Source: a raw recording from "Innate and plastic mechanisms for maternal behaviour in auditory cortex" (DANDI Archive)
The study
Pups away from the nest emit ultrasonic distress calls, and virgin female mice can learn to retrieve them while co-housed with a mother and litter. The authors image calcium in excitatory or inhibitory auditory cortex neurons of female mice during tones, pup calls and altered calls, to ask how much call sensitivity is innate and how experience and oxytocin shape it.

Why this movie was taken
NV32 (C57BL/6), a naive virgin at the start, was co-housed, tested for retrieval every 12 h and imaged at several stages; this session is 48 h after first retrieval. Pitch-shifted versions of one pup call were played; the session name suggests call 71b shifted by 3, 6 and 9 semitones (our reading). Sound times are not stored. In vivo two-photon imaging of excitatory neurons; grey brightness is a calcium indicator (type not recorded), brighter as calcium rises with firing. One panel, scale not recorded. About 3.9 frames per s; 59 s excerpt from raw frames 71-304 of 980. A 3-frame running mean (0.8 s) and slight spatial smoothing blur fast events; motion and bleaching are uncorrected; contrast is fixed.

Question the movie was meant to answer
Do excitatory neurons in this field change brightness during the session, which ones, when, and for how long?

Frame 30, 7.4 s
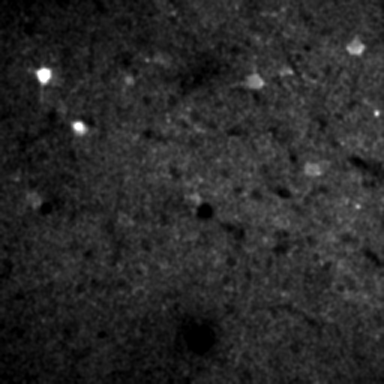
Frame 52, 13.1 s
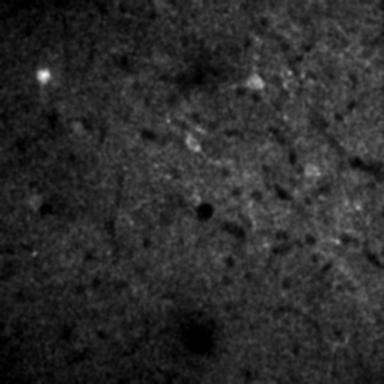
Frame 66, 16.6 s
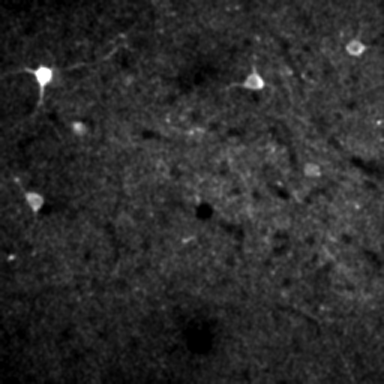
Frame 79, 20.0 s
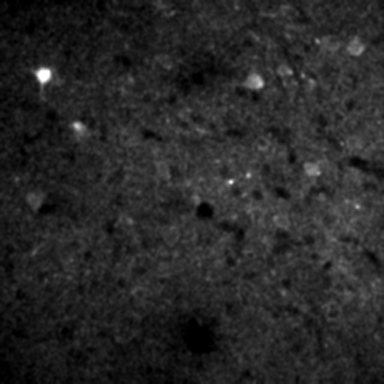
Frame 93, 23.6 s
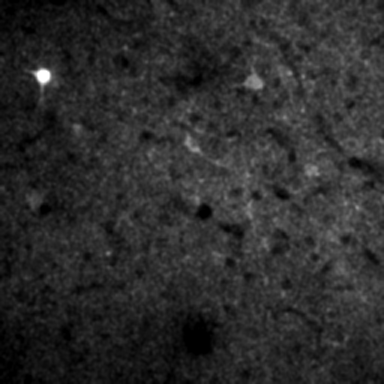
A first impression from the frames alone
One neuron and the field-wide neuropil share a beat of about 10.3 s that keeps its phase for six cycles. Seen in frames: the crescent cell is absent between events and rises near 2.7, 12.9, 23.4, 33.4, 43.8 and 54.1 s, each time with the neuropil. Inference: a repeated sound is the likeliest driver. An alternative the notes did not weigh is intrinsic: vasomotion and slow arousal cycles in mouse cortex also fall near 0.1 Hz (established knowledge). The tight spacing (10.0-10.6 s) favours an external clock, but the near match to vasomotion means it needs testing. One responsive soma amid a neuropil rise would fit a broad subthreshold or axonal input that makes few local cells spike.

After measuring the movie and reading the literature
Sound playback likely drives a clock-like cortical response
In one mouse hearing repeated pup calls, the background nerve-fibre signal and one neuron brightened together in six of six cycles about 10.24 seconds apart (40 camera frames), as expected if each follows a played sound, although the sound times were not stored.

The decisive test, matching these events to sound onsets, cannot be run because sound times were not stored, and the beat does not recur in any of five other movies. What follows is a confirmed rhythm with an inferred cause.

About every ten seconds the fine background of axons and dendrites brightens over most of the field, and a crescent-shaped cell near the centre brightens with it, in six of six cycles. A second cell with visible processes joins in four of six; nine other bright cells join in none or one. The crescent rises 0.9 to 3.3-fold while the tissue around it rises 8 to 22%, so it is not borrowing light from the background.

The beat is regular. Spacing is 40.00 frames for neuropil (SE 0.16) and 40.17 for the cell (SE 0.09, nearly two SE above 40); scatter is 0.66 and 0.38 frames. Forty is the best of fifty trial periods, p = 0.002 after allowing for that search. A self-timed rhythm with 10% jitter would be this regular in at most 0.5% of simulations, but one with 3% jitter would pass often, so a very precise internal rhythm is not excluded. Recordings of 980 and 1220 frames fit 40-frame trials plus 20; the 1450-frame file does not, and the two 1220-frame clips show no such beat.

Processing is unlikely to have made it. The 3-frame running mean and spatial smoothing blur onsets but have no 40-frame period; fixed contrast adds none; vessel lumens stay flat while neuropil rises 9%. The excerpt limits the count to six of roughly 24 presumed trials.

Against my reading: the three cycles with the largest image shifts also have the largest neuropil rises, so movement may enlarge the response; three cycles occur without notable shift. Axial motion, pupil and locomotion are unmeasured. Vessel outlines do not widen, but this measure is optically biased. One soma folds significantly about 3 s later than the rest, without clear trial-by-trial locking. A Fourier estimate gave 9.8 s.

Absence elsewhere has limits: full-size copies of this response are recovered in five of five movies, half-size in four, quarter-size in two. A response this large is absent there; a weaker one is not excluded.

The likeliest cause is ordinary sound-evoked activity, about 87%. Reliable, coherent neuropil beside less reliable cells is described in visual cortex (PMC5519560), and sparse pup-call responses in auditory cortex are known (PMC5830453). The source paper could not be opened. What remains is a candidate trial clock for one recording. Which input feeds the neuropil, and whether the cell ignores pitch, are untested.

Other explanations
1. Intrinsic ~0.1 Hz vasomotion or arousal (about 6%). For: similar period; not reproduced in other clips; a very regular rhythm (about 3% jitter) is not excluded by spacing alone. Against: integer-frame period, brief pulses, flat lumens. Vessel shadows shrink 6-14% with the rises (fixed threshold; 5-7% local) instead of widening, but brightening walls bias this measure. An earlier neuropil-normalised v2 area folded at p 0.0005 (v1 0.02), which taken alone would favour vessels; it is circular because neuropil is its denominator.
2. Sound-evoked movement or arousal as main carrier (about 5%). For: cycles at 13.0, 23.3 and 54.0 s have 1.0-1.65 px shifts and the three largest neuropil rises (14-17%); horizontal shift correlates with neuropil at 0.30. Against: cycles at 2.8, 33.5 and 43.8 s shift only 0.18-0.31 px (off-trial median 0.84) and still show neuropil +6-12% and crescent dF/F 0.9-2.6. Axial motion was not measured.
3. Trial-linked non-acoustic cue, such as equipment noise: included in the playback-locked reading; not separable without the log.
4. Laser, light leak, splice or display artefact (under 1%): flat lumens, spatial gradient, no outlier frame differences.
5. Neuropil bleed-through into the crescent (under 1%): its dF/F is 8-32 times the annulus.

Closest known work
Nearest opened: PMC5519560 (passages), two-photon imaging in mouse V1: stimulus-evoked neuropil is more reliable than neighbouring somata and coherent to at least 200 um. Same: reliable broad neuropil with few reliable somata. Differs: visual cortex, gratings, known stimulus times. Left as new: only the example in auditory cortex during pup-call playback, and a candidate trial clock for a file without sound times; neither is a new principle.
PMC5830453 (passages): sparse, heterogeneous A1 responses to pup USVs and enhanced reliability in mothers; differs in genetic tagging and patch recordings, no neuropil beat.
PMC11538960 (passages): two-photon L2/3 responses to adult USVs in young mice; neuropil only subtracted.
PMC11023696 (passages): spontaneous ~0.1 Hz vasomotion; supports the rival's frequency.
PMC2214813 (not opened; abstract): sparse sound responses in unanesthetized auditory cortex.

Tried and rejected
Fourier scan peaked at 9.80 s, which disagrees with 10.24 s; an inexact estimate because the rises are unequal pulses, and onset fits and folds agree on 40 frames. Neuropil-normalised vessel area: circular, replaced in a check. 'Boutonspot' bright at the first and fourth events: not locked, p 0.86. Beat in five other movies: not found, while the same test finds main and injected copies. Source paper not readable.

